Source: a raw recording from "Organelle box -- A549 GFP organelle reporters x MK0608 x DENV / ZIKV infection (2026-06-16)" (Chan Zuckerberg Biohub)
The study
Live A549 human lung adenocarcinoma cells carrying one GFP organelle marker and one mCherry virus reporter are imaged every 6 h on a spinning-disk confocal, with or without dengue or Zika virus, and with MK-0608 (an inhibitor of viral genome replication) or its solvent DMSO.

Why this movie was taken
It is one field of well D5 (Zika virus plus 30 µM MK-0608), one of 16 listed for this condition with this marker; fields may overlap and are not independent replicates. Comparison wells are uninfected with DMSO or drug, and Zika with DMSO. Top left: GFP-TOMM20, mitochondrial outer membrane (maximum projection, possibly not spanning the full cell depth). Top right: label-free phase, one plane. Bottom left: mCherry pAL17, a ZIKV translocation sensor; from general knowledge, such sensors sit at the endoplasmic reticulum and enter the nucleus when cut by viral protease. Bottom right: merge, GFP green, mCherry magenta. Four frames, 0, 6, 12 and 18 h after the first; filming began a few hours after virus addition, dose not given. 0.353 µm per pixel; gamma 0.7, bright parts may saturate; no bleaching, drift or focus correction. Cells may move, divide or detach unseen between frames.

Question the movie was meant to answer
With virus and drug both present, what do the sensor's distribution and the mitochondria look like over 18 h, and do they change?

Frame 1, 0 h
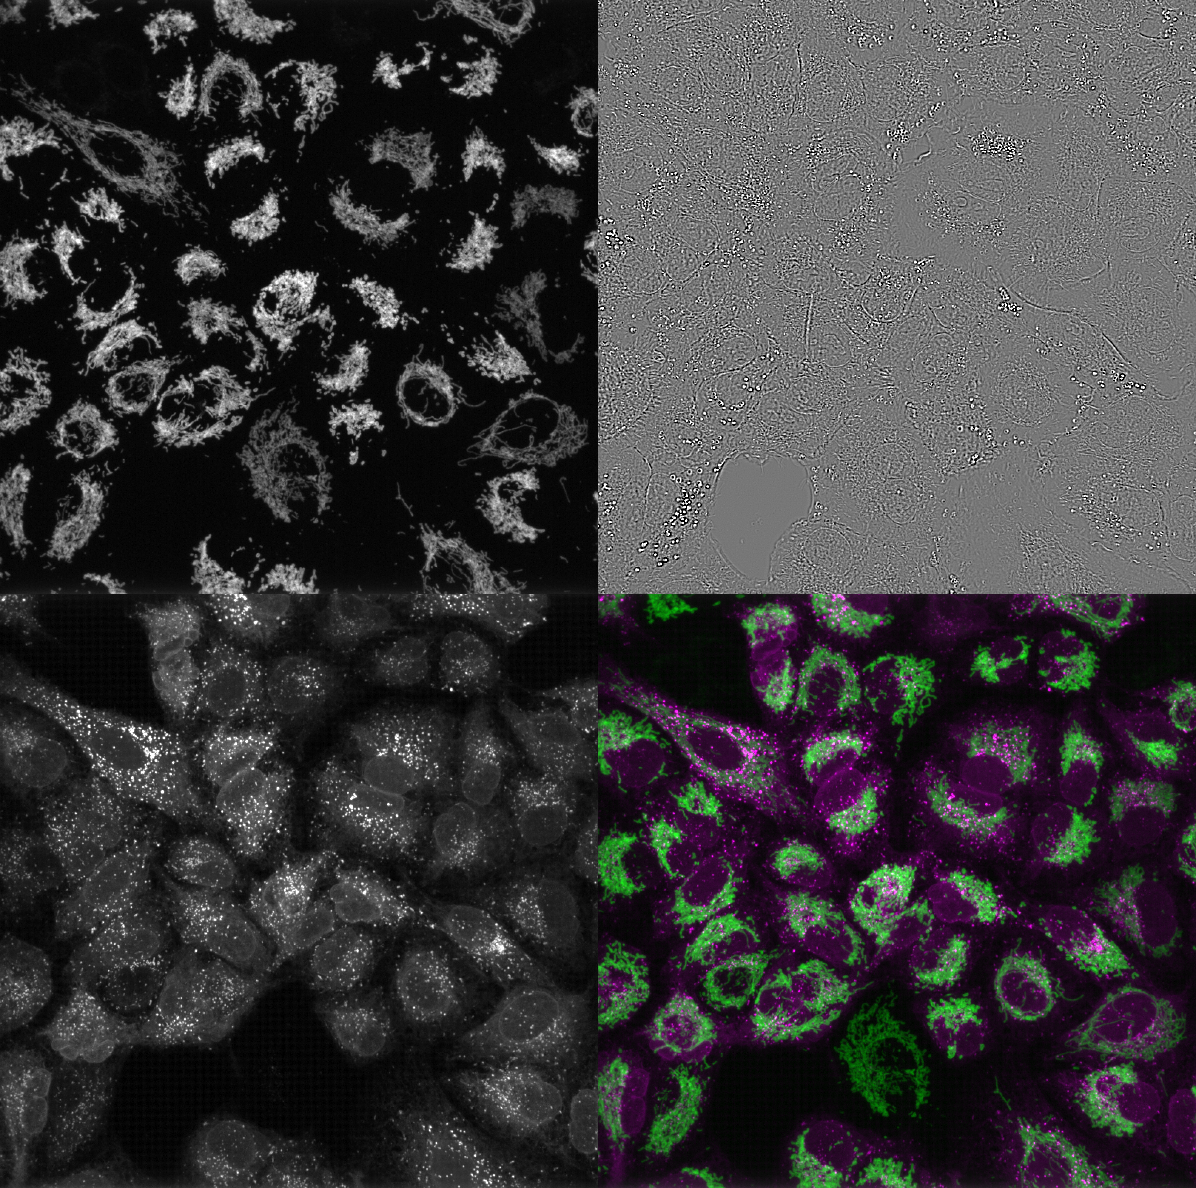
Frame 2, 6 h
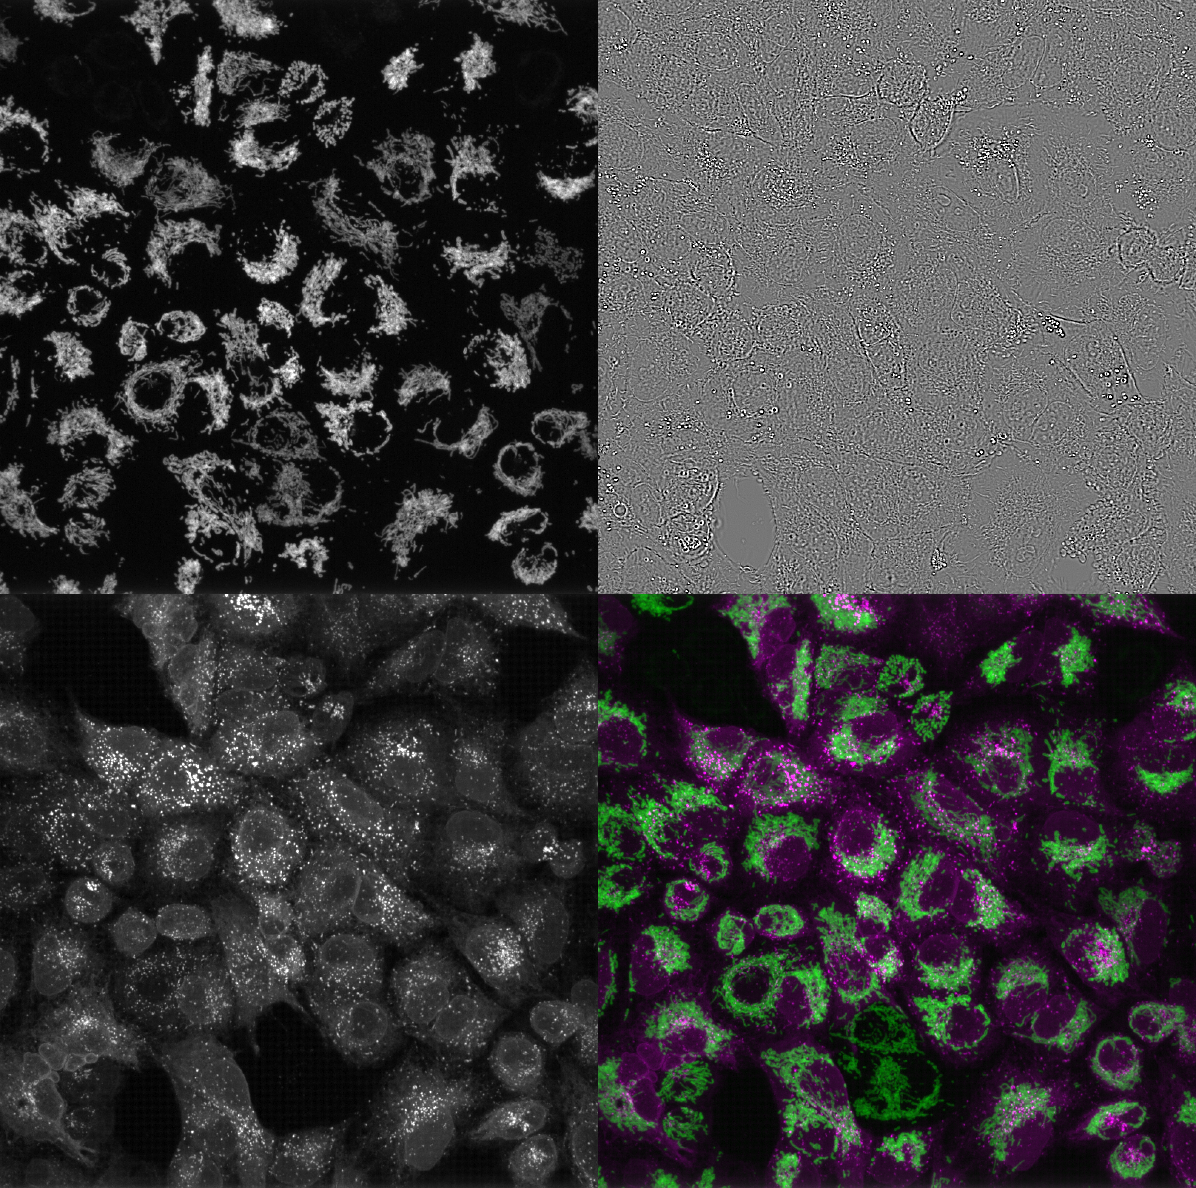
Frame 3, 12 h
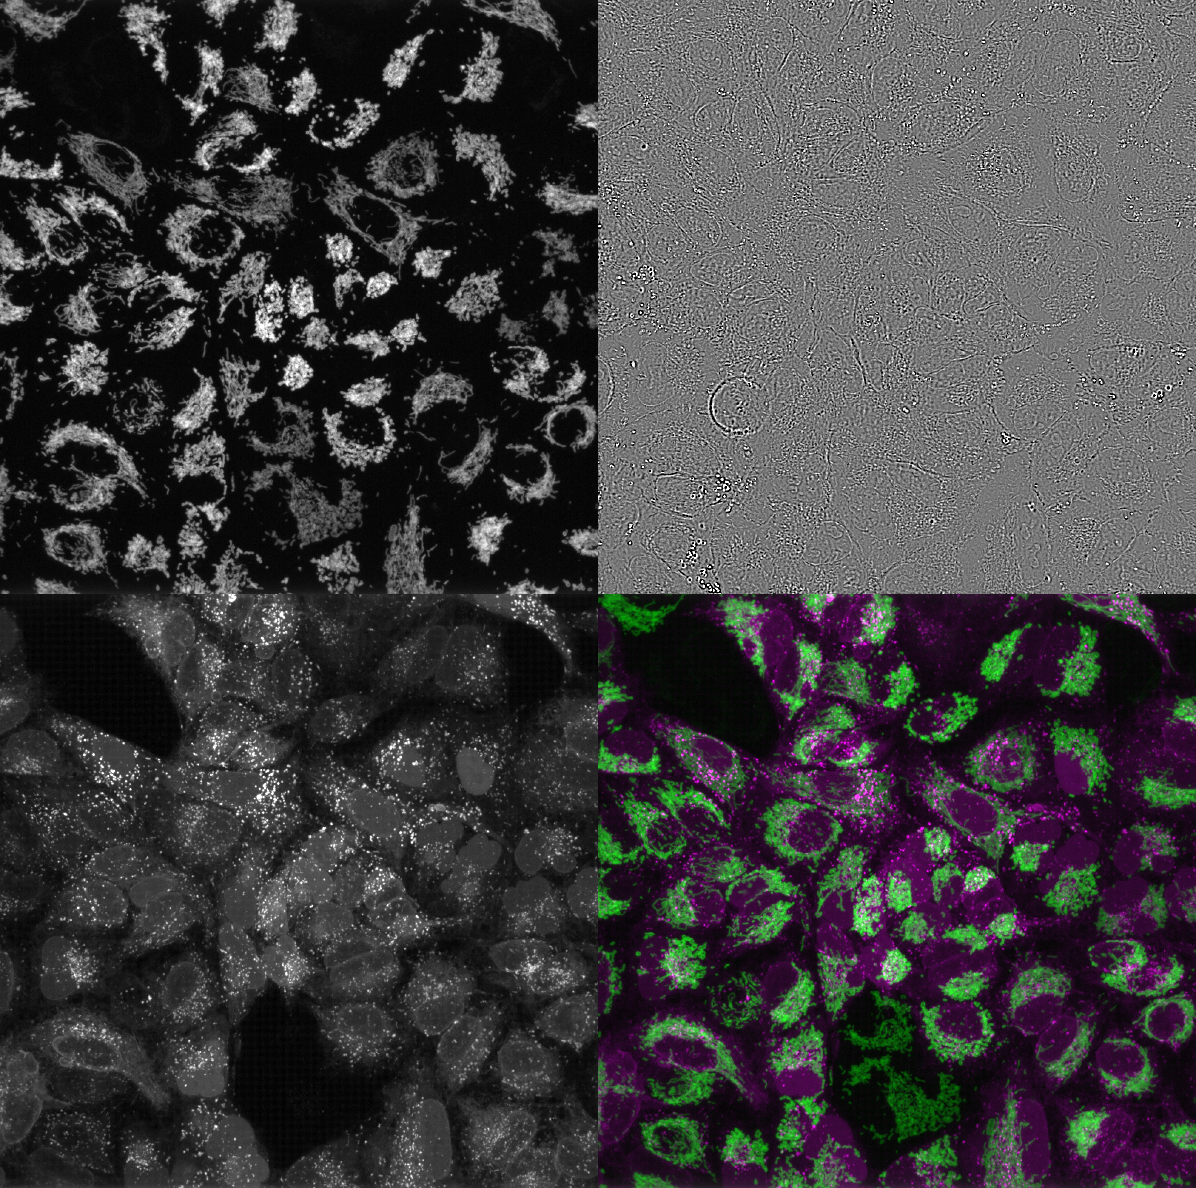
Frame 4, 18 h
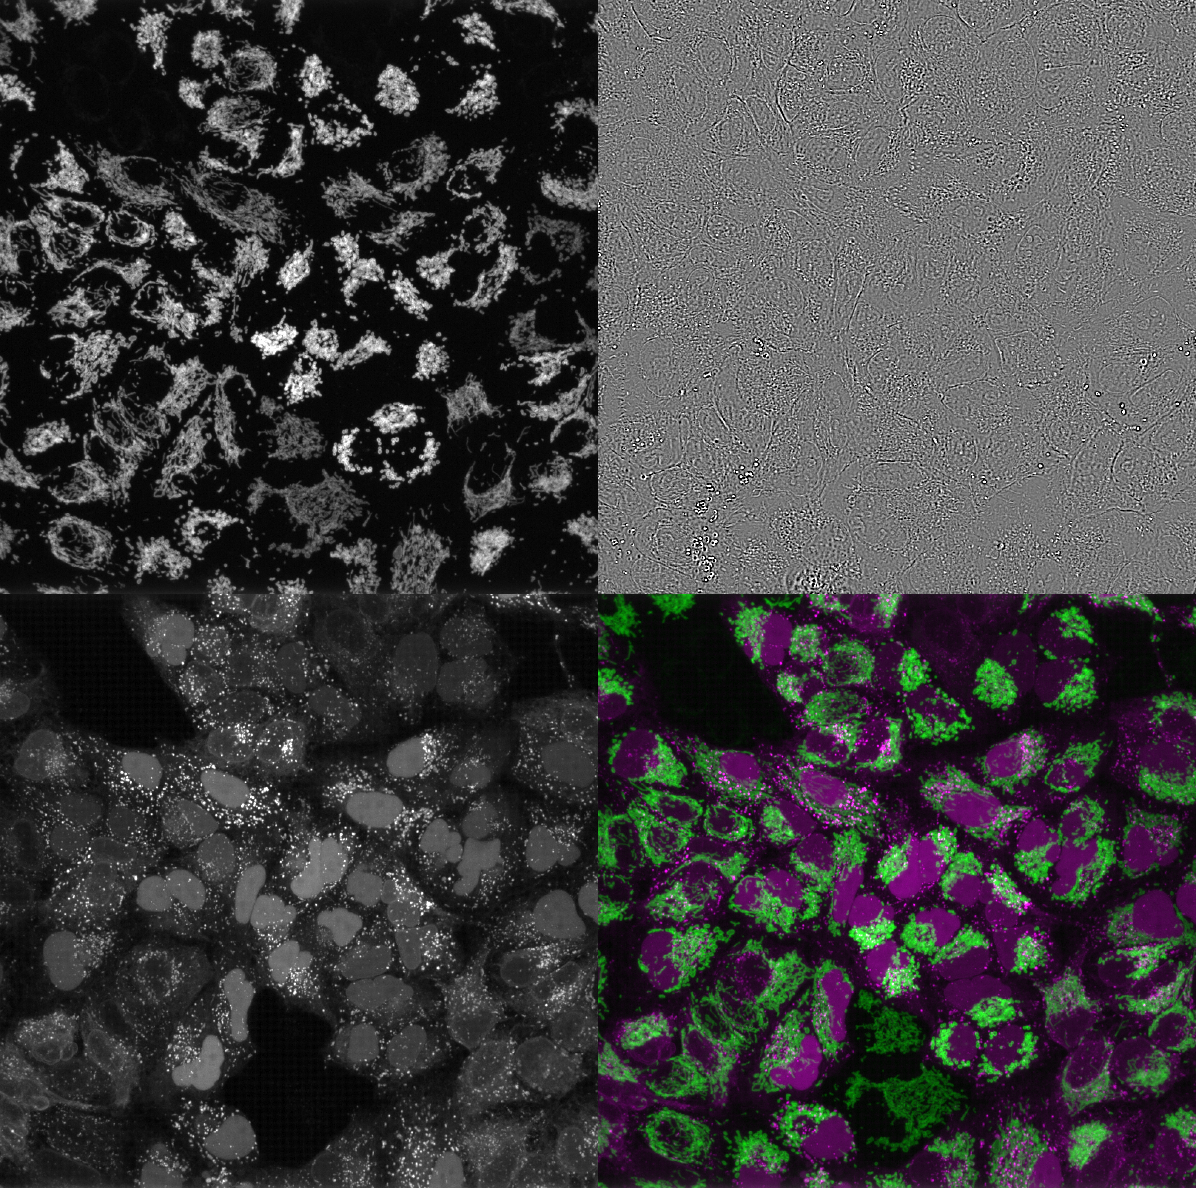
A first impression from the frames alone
Sensor cleavage breaks through MK-0608 late, rising from a few nuclei at 12 h to about two dozen at 18 h. The frames show smooth mCherry filling nuclei while the diffuse cytoplasmic pool darkens, as expected if NS2B-NS3 cuts the ER-held sensor. MK-0608 should block genome copying, so protease ought to stay low. The earlier counts are 3 bright nuclei here at 12 h and 23 at 18 h, against about 25 already at 12 h in solvent-treated Zika fields, and uninfected fields show none. The steep rise suggests replication that is delayed rather than stopped. Alternatives are protease translated from incoming genomes and accumulating slowly, late drug addition, slow activation of the nucleoside to its triphosphate in A549 cells, or cleaved mCherry adding up over time so that even a little protease eventually saturates the readout.

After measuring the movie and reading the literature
Antiviral postpones, does not prevent, Zika sensor signal
In three overlapping-or-neighbouring fields of one well of human lung cells given Zika virus plus the replication inhibitor MK-0608, a red sensor cut by the viral protease still filled 12 to 29 nuclei per field by 18 hours of filming, roughly one 6-hour frame later than in the single solvent-treated infected field examined, and not in two uninfected fields; why it is late was not tested.

Untested first: nothing here measures viral RNA, protease, drug dose or replicate wells, so the cause of what follows is inferred. The record describes the sensor only generally, as held at the endoplasmic reticulum until viral protease frees it to the nucleus; a published dengue reporter of that design lights nuclei from about 8 h after infection.

In the main field, nuclei are dim and rimmed at 6 h, faintly filled in places at 12 h and brightly filled at 18 h; a second field shows the same by eye. An automatic count gave 1, 0, 5, 22 filled nuclei at 0, 6, 12, 18 h. The two other drug fields, from the same well, gave 0, 0, 6, 29 and 0, 2, 6, 12. The one solvent-treated Zika field gave 0, 1, 21, 36. Two uninfected fields gave none of nuclear size. Thus 3 of 3 drug fields show it, 0 of 2 uninfected fields do, and 1 of 1 solvent field shows it sooner.

This ordering held at all 32 detector settings and in a measure needing no segmentation: bright, mitochondria-free area rose from 0.9-4.4% to 8.2-8.5% of cell area between 12 and 18 h with drug, against 11% and 13% with solvent and at most 2.5% at any time uninfected. The interpolated lag is about 5-8 h, loosely bounded by 6-h frames. Brightening is not bleaching, focus or repeated frames, and identical projection leaves uninfected nuclei unfilled.

Several results narrow the claim. At 12 h two of three drug fields lie within the uninfected range by area. Drug at 18 h equals solvent at 12 h only at the default threshold; stricter ones mostly put it lower. Cytoplasmic darkening exceeds uninfected drift in two of three drug fields. Crowded centres are not needed. Because the solvent field is also nearly blank until after 6 h, 'breaks through' suggests a block and escape that nobody saw; 'delayed and reduced' is what is shown.

The ordinary reading is partial inhibition feeding a cumulative sensor. The nearest opened paper found that this drug, tested at 10, 30 and 90 µM, did not completely stop Zika in human hepatocyte-like cells. Against it, 11 µM nearly abolished antigen in Vero cells, where EC50s run from 1.3 to 20 µM. Unequal wells remain possible with one well per arm. So does protease from incoming genomes, though in a yellow fever system that output was modest; a late steep rise favours amplification without proving it.

What is left as new is only the live timing of this sensor in A549 cells. Its use is a caution: a cumulative sensor scored late may understate an inhibitor. A protease inhibitor, a dose series and matched RNA and NS3 in replicate wells would decide.

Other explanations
1) Well difference (virus input, time of addition, cell state) rather than drug: about 0.17. For: one well per arm, one DMSO field, dose unstated, drug fields range 12-29 among themselves. Against: all three drug fields lag at 12 h at every setting. Not excluded. 2) Protease from incoming genomes with replication blocked, summed by the sensor: about 0.14. For: yellow fever incoming-genome translation resists a replication inhibitor. Against: that signal was modest compared with the replicating virus; here a long lag and steep rise to bright nuclei fit amplification better. Not excluded. 3) Late drug addition or slow triphosphate formation as main cause: about 0.06; timing unstated; published potency persisted with addition to about 10 h, but at 178 µM. 4) Virus-independent effect of drug, time or density: under 0.02 (0 of 2 uninfected fields). 5) Imaging artefact: under 0.01 for the presence of filled nuclei. 6) Resistance within one day: under 0.01 (inference).

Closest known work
Nearest: PMC6300258 (passages opened): the same drug (7DMA = MK-0608) at 10, 30, 90 µM lowers Zika RNA dose-dependently in human hepatocyte-like and Huh7 cells, but replication was not completely inhibited. Same: incomplete inhibition. Differs: RNA over days, other cells. Left as new: only the live, single-cell protease-sensor timing in A549. PMC4862633 (opened): same drug and virus in Vero, EC50 1.3-20 µM by assay, near-complete antigen block at 11 µM, RNA onset 10-12 h; endpoint assays. PMC9640912 (passages opened): ER-anchored NLS reporter cut by flavivirus protease, dengue signal from about 8 h, half-maximal about 14 h; same sensor principle, no such drug result in the passages read. PMC7157815 (passage opened): incoming yellow fever genome translation resists a replication inhibitor but is modest. PMC12737359 (passages opened): 7DMA at 50-100 µM gives 10- to 100-fold Usutu reduction. PMC5697845 (not opened, abstract only): dengue protease sensor moving Cre to the nucleus.

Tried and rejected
First blob detector: similar counts in uninfected and infected fields and missed obvious nuclei, dropped. My earlier statement that drug at 18 h equals DMSO at 12 h was narrowed after the sweep and area measure (0.083 versus 0.110) showed drug mostly lower. Cytoplasmic darkening rejected as a general feature (2 of 3 drug fields). Bleaching, focus, repeats and saturation rejected. Projection: the record states maximum projection for GFP and does not say how mCherry was projected; a projection adds out-of-plane cytoplasm over nuclei and would blur nuclear contrast and could place TOMM20 over nuclei, but the same processing leaves uninfected nuclei unfilled, so it does not produce the effect; it could bias counts in crowded fields. Six-hour sampling limits any lag to interpolation. Mitochondrial shape not compared with controls; no claim. C5_8 could not be opened (five-movie limit).

